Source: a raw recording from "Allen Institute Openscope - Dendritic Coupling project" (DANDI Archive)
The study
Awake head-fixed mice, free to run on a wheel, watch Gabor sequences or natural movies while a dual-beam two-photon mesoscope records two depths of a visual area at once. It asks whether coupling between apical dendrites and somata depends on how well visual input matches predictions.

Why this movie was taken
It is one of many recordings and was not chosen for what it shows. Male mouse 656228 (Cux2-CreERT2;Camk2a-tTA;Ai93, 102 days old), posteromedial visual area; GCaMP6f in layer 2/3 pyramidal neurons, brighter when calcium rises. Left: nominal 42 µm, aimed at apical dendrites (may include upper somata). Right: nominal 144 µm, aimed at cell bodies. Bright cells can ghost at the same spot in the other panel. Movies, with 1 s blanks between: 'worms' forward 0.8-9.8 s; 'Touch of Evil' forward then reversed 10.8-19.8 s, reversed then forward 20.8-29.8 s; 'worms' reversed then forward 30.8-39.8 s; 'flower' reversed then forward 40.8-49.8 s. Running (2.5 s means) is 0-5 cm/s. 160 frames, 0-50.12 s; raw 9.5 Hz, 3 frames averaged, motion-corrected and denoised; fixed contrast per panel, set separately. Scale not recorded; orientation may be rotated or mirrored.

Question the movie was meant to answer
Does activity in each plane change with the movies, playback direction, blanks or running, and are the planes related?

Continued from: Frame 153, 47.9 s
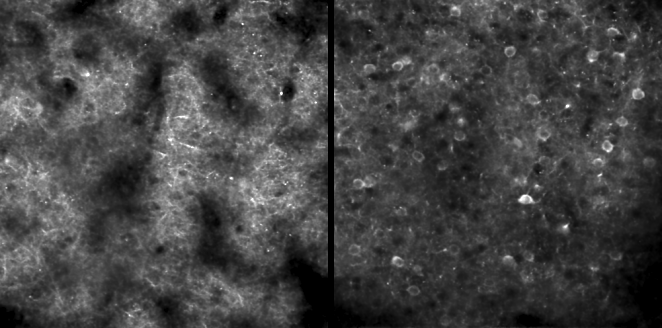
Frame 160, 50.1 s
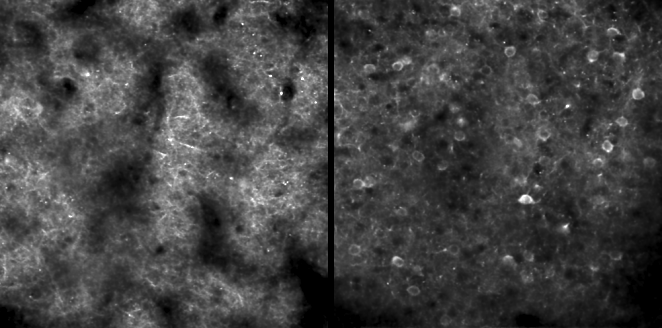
Layer 2/3 firing stays sparse to the end of "flower", and the clearest event is confined to a short piece of one shallow process. This curved segment brightens slightly at 49.2 s, peaks at 49.5 s, is weaker by 49.8 s and nearly back in the mesh at 50.1 s. No soma flares with it, so a local dendritic event, a stretch of active axon or a branch of an unimaged neuron all remain possible. It began before the blank at 49.8 s, so movie offset did not trigger it.

A few shallow spots elsewhere brighten around 49.8-50.1 s, perhaps boutons or spines, but the recording ends too soon to test for an offset response. In the deep plane, the short spot that appeared at 47.9 s peaks at 48.2 s and is fading by 48.5 s while its neighbouring soma barely changes, as expected of a thin neurite.

Across the recording, individual cells and processes fired on their own schedules, but some repeated: one soma burst twice with the same shallow segments, and the corner process flared four times with the same deep spots. No blank or presumed reversal brought a broad response. Single presentations cannot establish tuning to scene or direction. The busiest stretch, about 12.5-17.5 s, fell while the wheel was still, and the fastest running (20-22.5 s) was among the quietest in the shallow plane, so nothing here suggests that running raised activity, though bouts were slow and few.

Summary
Layer 2/3 pyramidal neurons receive input along their dendrites, including apical tufts near the pia. When they fire, calcium enters the soma and can enter the dendrites, brightening GCaMP6f. Here most somata stayed steady while a few fired on their own schedules, several of them repeatedly. One soma was active before the first movie, fell silent by 3.2 s, and fired again at 6.9-9.5, 11.7-14.2 and 26.8-29.0 s. Several fired in succession at 11.0-12.3 s, soon after "Touch of Evil" began. Two more fired at 14.5-15.1 s with their nearby processes, and the second of these burst again at 35.0-36.6 s, clearing by 38.1 s. During "flower" one soma fired briefly near 45.1 s.

Shallow processes flared just as sparsely, also with repeats. A corner process flared at 3.8, 13.9, 29.0 and 34.0 s, a set of edge branches at 4.1-4.7 and 14.2-15.1 s, and a group of beaded spots at 17.0 and 45.4 s. Continuous branches lit up at 19.2-19.5 s. Most events decayed within a second or two. The busiest moment was 15.1 s, with about 28 shallow sites active, but neither plane became active as a whole.

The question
The movie answers this only partly. Activity in both planes was densest during the first "Touch of Evil", several times that in its second showing, and sparsest during "flower". However, transients also occurred in the opening blank, and no blank or presumed mid-movie reversal brought a broad response. Single presentations cannot establish movie or direction preference. Activity did not rise with running: the busiest stretch fell at rest, and the shallow plane was nearly silent at 5 cm/s.

The planes are related for particular cells. The soma that burst at 14.8 and 35.0 s brightened the same shallow segments both times, including ones too far to the side to be ghosts, and these stayed flat during its weak event at 46.5 s. The patch directly over it is partly ghosting. The corner process always flared with deep spots displaced from it, probably the same neuron. The tuft-like flare at 19.5 s had no matching soma, but its parent may lie outside the imaged plane.

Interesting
1. Fine processes dimmed before their apparent parent somata at 14.8, 15.4 and 35.6 s, and shallow partners followed only strong bursts. Thin dendrites may extrude calcium faster, or only fast spiking may invade them; both fit work on layer 5 neurons [PMC6974354]. I am confident of the order but not the cause, because the somata saturated. Unsaturated, faster imaging of traced neurons during evoked spike trains would separate these. In a recording of this field three days later, one of the side segments again brightened with this soma.

2. Shallow activity took two forms: continuous branches (19.5 s) and beaded spots that rose and fell together (16.4-18.0 and 45.4 s). These may be dendrites and boutons of local axons, so counting all shallow signals as apical dendrites could understate coupling. Confidence is moderate. Sparse labelling with volumetric tracing, or a soma- and dendrite-restricted indicator, would test this. The corner process also began about 3 s after the onset of three different clips, which suggests a slow input or chance more than a scene; many repeats would tell.

3. One soma stayed bright from 0 to 50.1 s while its neighbours were dim, varying no more than a steady neighbour. It was also bright in recordings seven days earlier and three days later. Heavy indicator load, high resting calcium or sustained firing could explain it; I favour the first two, with low confidence. Calcium-insensitive excitation or lifetime imaging, plus targeted electrical recording, would distinguish them and show whether the cell is healthy.

